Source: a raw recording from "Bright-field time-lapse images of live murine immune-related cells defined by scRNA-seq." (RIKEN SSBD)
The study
The depositors filmed single live mouse cells without labels, then isolated each with an automated cell picker and assigned its type by single-cell RNA sequencing. One set covers three cell lines (T cell, leukemia, hematopoietic progenitor); the other covers primary blood CD4+ T, CD8+ T and B cells.

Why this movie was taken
It is one of many recordings pairing a cell's bright-field appearance over time with its sequencing-defined type; it was not chosen for a particular event. This cell was assigned to the hematopoietic progenitor line; the three lines were apparently imaged as a mixture (inferred from the file name). Greyscale transmitted light, Nikon Ti2-E, 20x objective, one focal plane. Brightness is optical contrast and depends on focus; there is no reporter. 30 frames, 1 min apart, 0 to 29 min. The field is a 32 x 32 µm crop, enlarged 4x to 0.08 µm per pixel, with fixed contrast. The crop appears re-centred on the cell in each frame, so travel cannot be measured and neighbours may shift; any other cell is of unknown type. No treatment or control is recorded; medium, temperature and substrate are unknown.

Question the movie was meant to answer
What do the outline, size and internal texture of this cell look like over 29 min, and do they change?

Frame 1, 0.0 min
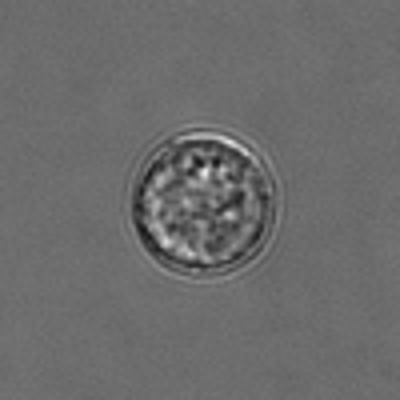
The subject is a single living mouse cell from a hematopoietic progenitor line, a proliferating blood precursor type that in culture usually grows in suspension or only loosely attached. Such a cell generally has a large nucleus in a rather thin cytoplasm packed with mitochondria, vesicles and ribosomes. Beneath its membrane, an actomyosin cortex pulls inward against the pressure of the cytoplasm; when that tension is even and adhesion weak, the cell rounds up, and where it is uneven the cell can bleb, ruffle or polarise. The recording asks whether outline, size and internal texture hold steady over 29 min, so that appearance can be compared with a type assigned by sequencing.

At the start the cell has a nearly circular outline about 11 µm across, with no protrusion, bleb, furrow or touching neighbour, which fits an evenly tensed cortex and little spreading; that it is a sphere is inferred, because its height is not seen. Its margin can be followed all round, though only one flank has a bright rim, so membrane integrity is likely rather than shown. The interior is coarsely granular because dense structures refract light differently from their surroundings. The strongest granules, off-centre near one edge, are probably vesicles, lipid droplets or mitochondrial clusters; nearer the centre, chromatin and nucleoli could add to the texture, since no nuclear boundary can be traced. Roundness alone cannot separate a resting suspended cell from one rounding for mitosis.

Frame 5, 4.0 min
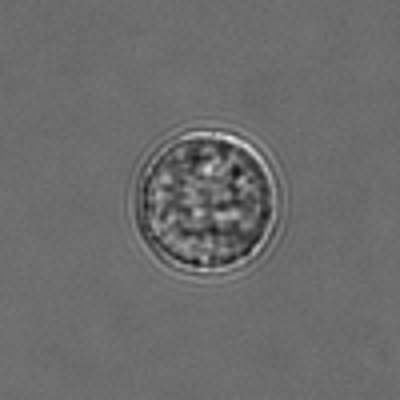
The cell holds its round outline while its contents shift only modestly from minute to minute. Its diameter stays close to 11 µm and the margin remains continuous, so the cortex is probably still balancing internal pressure evenly, with no sign of spreading, polarising or net swelling. Small irregularities interrupt the margin at 2 min and, elsewhere along the same dim flank, at 3 min; both are gone by 4 min. They could be brief ruffles, tiny blebs or granules pressed against the cortex, and single frames cannot decide.

Inside, much of the granule pattern carries over between frames, though it fades over several minutes. A dark granule off-centre near the brighter flank can be tentatively followed from 1 to 4 min within about 0.7 µm. The texture as a whole also turns about 8 degrees in the first minute and about as far back in the second, as a loosely held cell might rock. On top of that, organelles probably jostle through thermal motion and cytoskeletal forces; in live Jurkat T cells, slow movements of internal particles depend on ATP and myosin II (PMC8222795). Slight focus drift, suggested by the changing rim contrast, could also alter the pattern. No cleavage furrow or elongation has appeared, but four minutes is too short to exclude mitotic rounding.

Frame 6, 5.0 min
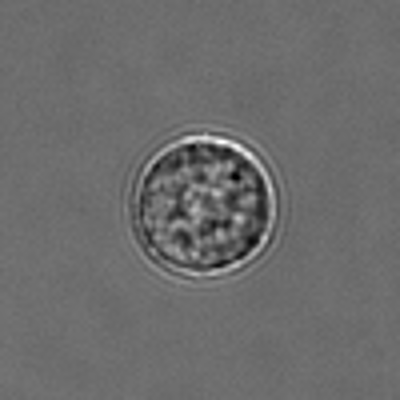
The cell keeps its round form, still about 11 µm across with a continuous margin, so cortical tension and internal pressure probably remain in balance. More of the interior has been redrawn within this minute than in the minutes before, but one compact, strongly contrasting granule lies at nearly the same place relative to the cell's centre in both frames, and was already near there at 3 min. It is probably a lipid droplet or vesicle. Its persistence makes a large turn of the cell in the plane of view less likely, though a roll about an axis passing near the granule would leave it in place.

Organelles moving independently would explain the rest: small ones jostle freely, while a larger one, or one caught in the cytoskeleton or wedged between nucleus and cortex, would stay put. A slight focus change could still account for part of the difference. The cell shows no elongation or furrow.

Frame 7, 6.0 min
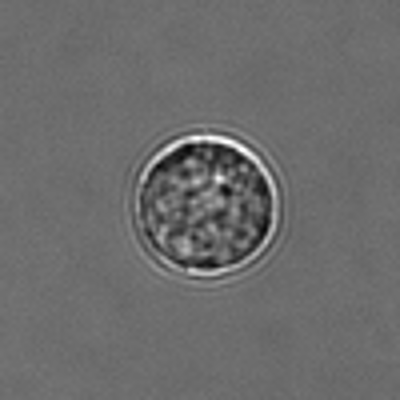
The cell remains round at about 11 µm, so its cortex probably still contains the cytoplasm under even tension, but its internal pattern is lost almost completely within this minute. The whole cell also shifts by about 1.2 µm against the faint fixed background, more than in the minutes before. Unless the stage moved, a loosely attached cell that rolled over this distance would turn by roughly 13 degrees, carrying some organelles out of the focal plane and others into it, so rolling probably contributes to the new texture.

A compact, strongly contrasting granule now lies about 2 µm from the cell's centre. If it is the one seen at 5 min, it has moved roughly 1.5 µm inward. Motor-driven vesicles in other cells can cover that distance in seconds, so a short run along a microtubule, net random jostling or a turn of the whole cell would each fit. Too few neighbouring granules can be matched to show whether they moved together. A new high-contrast spot beside the granule may be another organelle brought into focus. The cell shows no furrow, elongation or sustained bleb.

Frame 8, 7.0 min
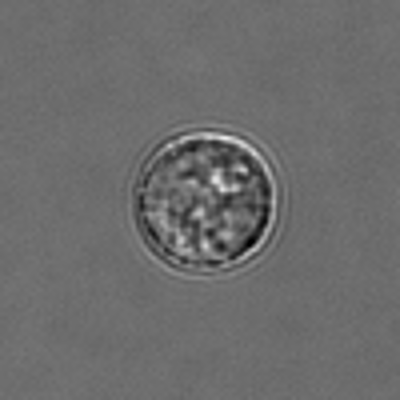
The cell stays round at about 11 µm with no bleb, elongation or furrow, so its cortex is probably still under fairly even tension. Its internal pattern is again almost wholly replaced, while the cell drifts about 1.5 µm against the faint fixed background. A small bright refractile body keeps its position relative to the cell's centre to within roughly 0.3 µm. If it is the same body, a large turn in the plane of view is unlikely, but rolling about an axis lying in that plane would move bodies mainly up or down and remains a good explanation.

The compact granule beside it has lost its dark contrast, and a bright patch lies where it was. Vesicles and lipid droplets can reverse contrast as they shift along the optical axis, so it may have moved up or down, as rolling would do, rather than travelled or vanished. Vesicles gathering there is another possibility. Most of the margin has also weakened, which points to a small change in cell height or focus that could produce part of the new texture; it need not mean the membrane has changed.

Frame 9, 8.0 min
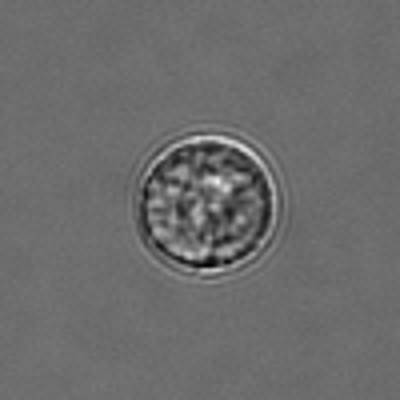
The cell keeps its round outline of about 11 µm while most of its texture is replaced again, so the cortex is probably still under even tension around contents that are moving or turning. The cell drifts a further 1.4 µm or so against the faint fixed background; rolling over that distance would tilt it by about 15 degrees and could account for much of the change. The margin has regained some contrast, which supports the reading at 7 min that a small change in height or focus, not membrane damage, caused the weakening.

The bright patch about 2 µm from the centre persists in nearly the same place, though its outline has changed. A vesicle cluster held there for a minute would fit, as would one body slightly out of focus. Most other granules cannot be matched, including the dark pair near the opposite margin.

The darkest stretch just inside the margin has shifted by roughly an eighth of the circumference. Because the patch did not turn with it, a large in-plane turn is unlikely; a tilt of the cell or uneven light at its edge are better candidates. No furrow, elongation or bleb has formed.

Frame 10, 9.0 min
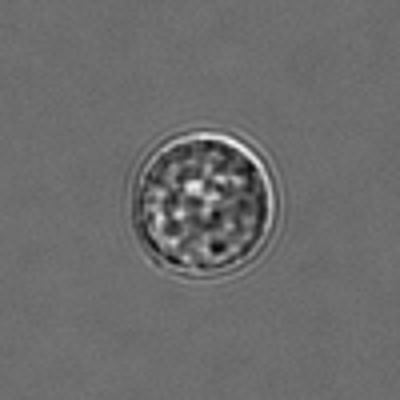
The texture has changed again inside a cell that stays round at about 11 µm, so the cortex probably remains under even tension. The cell also drifts another 1.5 µm or so against the faint fixed background, and the tilt that rolling would bring could exchange the organelles in view. A compact dark body now stands out roughly 1.5 µm inside the margin. A lipid droplet or dense vesicle coming into focus would explain it. A weaker dark body lay at almost the same place at 7 min and only a fainter dark band at 8 min, so it may have dipped out of this plane and returned. It could also be material moved inward from the cortex, since the darkest stretch beneath the nearby margin has broken up.

The brightest patch now lies about 1.5 µm from the centre, on the other side of its former position. If it is the same cluster, it moved about 1.5 µm; weaker bright spots near the old site make a different match equally possible, so its apparent stability at 8 min is poor evidence against rolling. The margin has faded along one side again, probably through focus or tilt. The cell forms no bleb or furrow.

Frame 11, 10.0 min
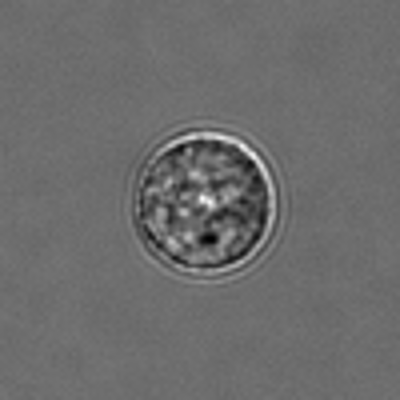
The cell's contents keep changing within a round outline still about 11 µm across, and for once a prominent body can probably be followed. The dense dark body seen at 9 min persists, now broader and about 1 µm from its earlier place, partly inward from the margin. Its persistence supports a real structure, probably a lipid droplet, a dense vesicle or a small cluster, rather than a one-frame focus pattern. Random jostling, a short motor-driven run or a modest turn of the cell could cover that distance in a minute; the broadening could mean a second body beside it or a shift in depth.

A small bright body on the other side moved only about 0.3 µm, which makes a large in-plane turn of the whole cell unlikely. The dark band under the nearby cortex also kept its position, but shading at the margin may follow the illumination rather than the cell and is weak evidence. The cell still drifts about 0.8 µm against the faint background, so a tilt remains possible. The bright patch now near the centre cannot be matched confidently. The faded margin has partly recovered, again suggesting focus or tilt, and no furrow or bleb has formed.

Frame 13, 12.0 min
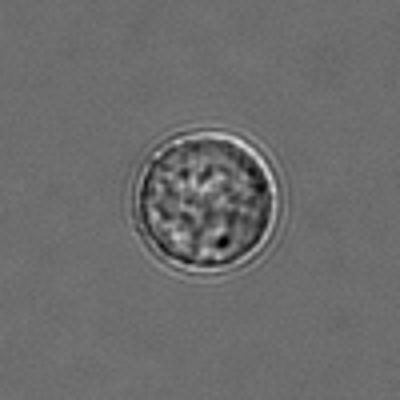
The cell shifts its contents within a stable round outline about 11 µm across, and the dense dark body can be followed for a fourth frame. Since 10 min it has moved about 1 µm, mostly parallel to the nearby margin and faster in the second minute, while becoming compact again. Its persistence favours a lipid droplet, dense vesicle or small cluster; the earlier broadening was probably a neighbour or a change in depth. Between 11 and 12 min the body moves about 13 degrees around the cell's centre, and the granules in that half appear to shift the same way by a similar angle, while the other half does not clearly follow. Local cytoplasmic flow or a tilted turn of the whole cell would therefore explain its path as well as separate transport would. The bright material near the centre has dispersed or left focus and cannot be followed.

A tiny bump interrupts the margin at 11 min and is only a faint irregularity at 12 min. It may be a small bleb or ruffle, or a particle touching the membrane. The cell otherwise stays smooth, with no furrow or elongation, so its cortex probably still carries even tension.

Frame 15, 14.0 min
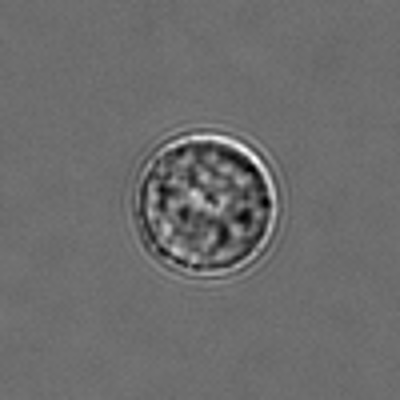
The cell's organelles keep moving separately beneath a stable cortex. Between 12 and 13 min, the dense dark body stays within about 0.2 µm of its place relative to the cell's centre but weakens, and a second one stands out about 1.5 µm away, farther inward. By 14 min two dark bodies remain. If they are the same pair, each has shifted about 1 µm in roughly the same direction while their spacing widened to about 2 µm. The match is uncertain.

A smaller granule across the cell moved only about 0.2 µm from 13 to 14 min, which argues against in-plane rolling. Local cytoplasmic flow or separate motor-driven steps would fit better, though tilt or depth change could imitate them. The pause then faster shift suggests intermittent motion, but two intervals cannot establish it.

The marginal irregularity is no longer evident, consistent with a transient ruffle or passing particle. The cell stays round at about 11 µm, without a sustained bleb or furrow.

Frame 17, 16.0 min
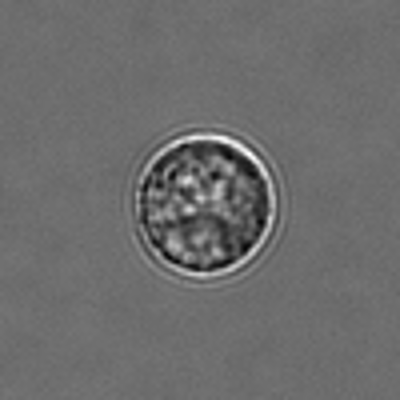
The cell's dense bodies drop out of view one after another while its outline stays the same. By 15 min the dark body nearer the margin has gone. The other persists, about 0.5 µm from its last place, and the small granule across the cell stays within roughly 0.2 µm, so in-plane rolling again looks unlikely. By 16 min neither can be followed. Losing both while the rim becomes more evenly bright points to a change in depth, tilt or focus rather than breakdown of the organelles.

At 16 min a curved dark band about 3.5 µm across appears in one half of the cell, arching over a paler, coarse patch. It could be part of the nuclear edge, a large vacuole, or organelles that happen to line up, and one frame cannot decide. It is not a furrow, since the margin beside it is not indented. The cell remains round at about 11 µm, so its cortex is probably still under even tension.

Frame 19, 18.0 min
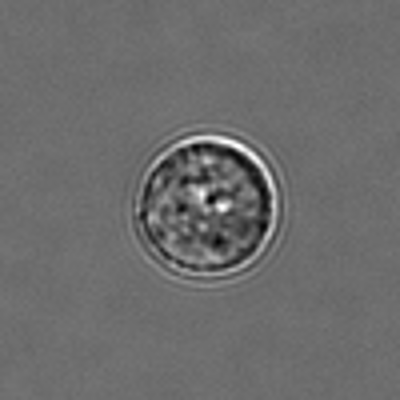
The cell goes on reshuffling its organelles inside a round outline about 11 µm across, so its cortex is probably still under even tension. The curved dark band breaks into fragments by 17 min and cannot be traced at 18 min, which favours a chance alignment of organelles over a nuclear edge or large vacuole, although either could have left focus.

Two dark bodies at 17 min can tentatively be matched at 18 min, shifted by about 0.4 and 1.1 µm. Both shifts carry them in the same direction around the cell's centre by roughly 12 degrees, so slight rolling is again plausible here. Their spacing shrinks from about 4.8 to 4.0 µm, so in-plane rotation alone cannot explain it; tilt or separate transport must contribute.

Near the centre, a dark body flanked by bright spots now stands out, probably refractile vesicles or a lipid droplet that moved into this plane. No furrow or sustained bleb has formed.

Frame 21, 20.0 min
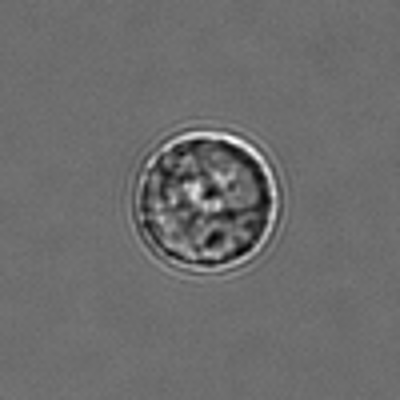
The cell's interior has become steadier: much of its central pattern now carries over from minute to minute, with little turning. The dark body near the centre, another about 3 µm away toward the margin and a third about 2 µm from the centre on the opposite side each stay within about 0.5 µm of their places relative to the cell's centre, and bright spots flanking the central body persist too. The slight rolling considered at 18 min has not continued, and the cell hardly drifts, so it is probably held more firmly or simply left undisturbed. The bodies could be lipid droplets, dense vesicles or small clusters held by cytoskeleton or crowding. Those near the centre could equally be nucleoli or dense chromatin, since a progenitor's large nucleus should fill much of this plane.

The central body weakens at 19 min and strengthens again by 20 min, so a fading body need not have moved away or broken up; a small change in depth would suffice. The outer one broadens to about 1.5 µm within a pale surround, through defocus or a neighbour joining it.

By 20 min a smoother region a few micrometres wide, partly bounded by a dark band, lies between centre and margin. It may be part of the nucleus or simply organelle-poor cytoplasm. The cell stays round at about 11 µm, without a furrow or distinct bleb.

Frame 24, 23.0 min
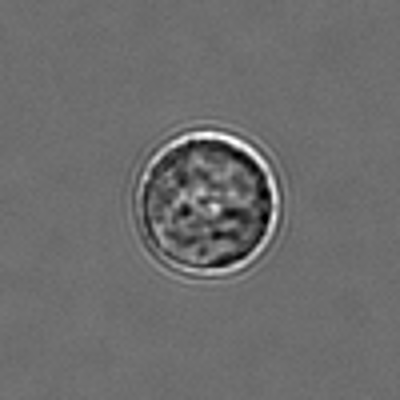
The cell's central bodies keep their arrangement for minutes, and between 21 and 22 min the contents turn together by about 10 degrees. Every sector of the texture shifts the same way round, and the dark band beside the smooth region tilts with it. A small turn of the whole loosely attached cell would explain this best; nucleus and cytoplasm turning together inside a fixed cortex is also possible. Little of the turn is undone by 23 min.

The dark body near the centre is only faint at 21 min, returns at almost the same place at 22 min and cannot be confidently traced at 23 min. A bright spot beside it persists throughout, within about 0.5 µm, and another dark body about 2 µm from the centre stays within about 0.3 µm and sharpens by 23 min. Bodies so near the axis move little in a small turn. Depth changes or focus shifts fit the flicker better than structures forming and dissolving; crowding, cytoskeletal attachment or position inside the nucleus may hold them.

The outer dark body fades at 21 min and cannot be matched securely to the elongated dark patch seen about 1 µm away afterwards. The smooth region becomes granular, weakening its reading as nucleus. The cell stays round at about 11 µm, without furrow or bleb, consistent with an evenly tensed cortex.

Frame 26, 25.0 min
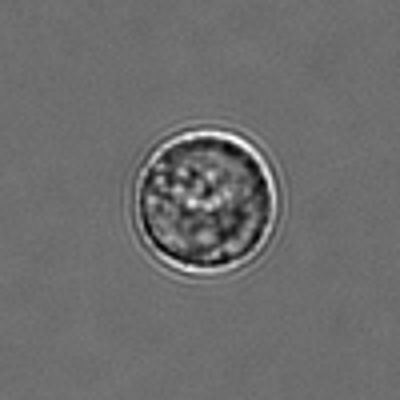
The cell keeps its central bodies in place while small refractile bodies come into view around them. The dark body near the centre, untraceable at 23 min, stands out again at 24 min, and at 25 min a dark body lies within about 0.3 µm of that place. This adds to the evidence that its disappearances reflect depth or focus. The dark body about 2 µm from the centre also stays within about 0.3 µm through 25 min, though it weakens. Such bodies may be organelles held by cytoskeleton or crowding, or dense parts of the nucleus.

By 25 min numerous bright granules, roughly half a micron across, occupy one half of the cell and surround the central body. They are probably vesicles, lipid droplets or mitochondria that a small tilt or focus change brought into this plane; the nearby margin faded at 24 min and recovered with them. Organelles gathering beside the nucleus is possible, but one frame cannot show it. The underlying texture carries over well from 24 to 25 min, apart from a turn of about 6 degrees. The cell remains round at about 11 µm without furrow or bleb.

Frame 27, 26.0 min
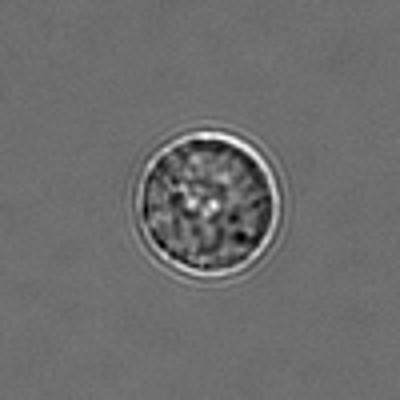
The cell keeps two refractile bodies anchored near its centre while most of the granules around them fade from this plane. The pair, about 1.5 µm apart, each stay within roughly 0.3 µm of their places relative to the cell's centre and the line joining them hardly turns, so a large in-plane rotation is again unlikely. They are probably vesicles or lipid droplets held by cytoskeleton or crowding.

The numerous bright granules that filled one half at 25 min are largely gone after a minute, which favours tilt or focus over a lasting gathering beside the nucleus. The dark central body above the pair cannot be traced either, as in its earlier disappearances.

Across the cell, a diffuse dark patch gives way to two compact dark bodies about 1.6 µm apart. They may be the same material brought into sharper focus, or separate organelles arriving. The cell stays round at about 11 µm without furrow or bleb, so its cortex probably remains evenly tensed.

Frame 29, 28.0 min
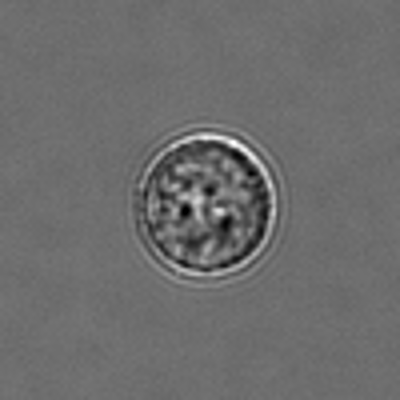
The cell keeps a round outline about 11 µm across while parts of its interior shift and others hold. One of the bright pair fades beyond confident tracing by 27 min. The other weakens in place, and the bright spot at 28 min, if the same body, has moved about 0.5 µm outward. A dark body about 2 µm from the centre stays near its place over both minutes and becomes the strongest in the cell by 28 min, so some central structures remain held, whether organelles tethered in the cytoplasm or dense parts of the nucleus.

The two dark bodies seen at 26 min cannot be matched securely to the pair lying farther around the cell at 27 min. A faint dark body near the centre sharpens by 28 min less than 1 µm from its place, so a small depth change probably reveals it. One of the 27 min pair may have moved about 1.2 µm inward. The cell also drifts about 1.6 µm against the faint fixed background between 26 and 27 min, so a slight roll or tilt probably adds to local jostling; no single in-plane turn accounts for these shifts.

A small marginal irregularity at 27 min does not grow into a bleb, and that side fades by 28 min, probably through tilt or focus. The cell forms no furrow.

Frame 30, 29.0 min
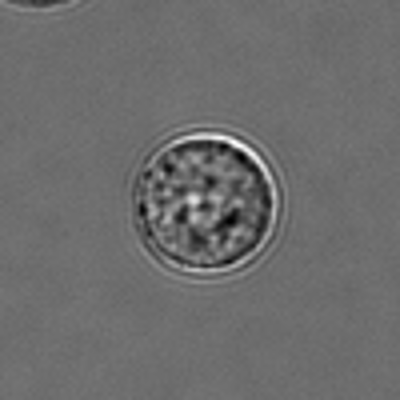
The cell ends the recording as it began, round and about 11 µm across with its contents still shifting. Three dark bodies can be tentatively matched over this minute: each shifts about 0.4 to 0.7 µm outward, and they spread apart. The line joining the lower two turns by roughly 15 degrees, but the third does not turn with them and the spacings grow, so separate movement, perhaps with slight tilt, fits better than in-plane rolling. A diffuse bright area near the centre becomes a compact spot, as a vesicle or droplet entering focus could do.

Dark spots interrupt the weakened margin on one flank; they may be granules near the cortex or an effect of tilt. Another cell's edge enters the field about 15 µm away, without contact. Against the faint fixed background the tracked cell moved only about 0.6 µm, and not toward the newcomer, while the newcomer advanced by at least 2 µm, so the neighbour probably did the moving, by migration or drift.

Over 29 min the texture keeps changing while size and outline hold, fastest from about 5 to 12 min and more slowly after about 16 min. An evenly tensed cortex around active contents, in a cell that sometimes turns slightly, probably explains this. No furrow appeared, but a rounded cell before division cannot be excluded.

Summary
This hematopoietic progenitor-line cell keeps a steady round boundary while its contents rearrange. An actomyosin cortex under even tension, balanced by internal pressure and with little adhesion, would explain an outline that stays about 11 µm across from 0 to 29 min. Brief marginal irregularities at 2–3, 11–12 and 27 min never grow into a sustained bleb. Two sibling cells of the same line, filmed the same way, bulged and flattened repeatedly, so this calm outline belongs to this cell rather than to the line.

The interior changes at an uneven pace. From 0 to 4 min much of the granule pattern carries over each minute. From 5 to 8 min it is replaced almost completely each minute, and only partly matches until about 12 min, while the cell drifts about 1 to 1.5 µm in most minutes against the faint fixed background. From about 17 to 27 min a group of central bodies holds its arrangement within roughly 0.5 µm, fading and returning, probably through depth or focus. Between 21 and 22 min the whole texture turns together by about 10 degrees. Slight turning or rolling of a loosely attached cell therefore contributes, alongside unequal shifts of single bodies that suggest jostling or transport. The cell forms no furrow. A neighbour's edge appears only at 29 min, without contact, and probably did most of the approaching.

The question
The movie answers clearly for outline and size, and partly for texture. The outline is round and its diameter varies by only a few per cent, without net spreading, swelling or elongation within measurement error. Height was not measured, so a spherical shape and constant volume are inferences.

The interior stays coarsely granular, but the arrangement and contrast of the granules change throughout, fastest at about 5–12 min and more slowly after about 16 min. One focal plane and 1-min intervals cannot fully separate organelle movement from rolling, tilt or focus drift, and no nuclear edge is traceable, so some central granules could be nucleoli or chromatin. One cell cannot show which features distinguish this line. Nor can roundness exclude preparation for division: in HeLa cells, cortical tension rises strongly in mitosis even when the cells compared are already round (PMC7423972).

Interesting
1. Several central bodies hold position at about 17–27 min, one of them, about 2 µm from the centre, at 20–29 min. They may be tethered organelles, organelles crowded against the nucleus, or nucleoli and dense chromatin within it. Confidence is fairly high for the persistence and low for the identity. Faster z-stacks with DNA, nucleolar, lipid-droplet and mitochondrial dyes, with and without nocodazole or latrunculin, would test this.

2. The pattern is lost fastest when the cell drifts most (5–9 min), and across the movie larger drift loosely goes with less carry-over. Rolling on a weakly adhesive surface would do this, since 1.4 µm of rolling tilts the cell by about 15 degrees. Confidence is low to moderate, because stage movement could add to the drift and the link is weak. A surface label or attached bead, with the cell on adhesive and non-adhesive coatings, would separate rolling from internal mixing.

3. Small marginal irregularities appear and vanish within one or two minutes. They could be tiny blebs that the cortex retracts, or brief ruffles. Confidence is low, since all lie along the flank where the rim is dimmest, and granules or passing particles could mimic them. The opposite flank keeps a bright rim with dark shading inside it on the same side through nearly the whole movie, even while the contents are replaced; off-axis light through the well is therefore likelier than a fixed cortical structure. Imaging membrane and F-actin markers every second or two, then inhibiting myosin, would show whether the cortex drives the irregularities.

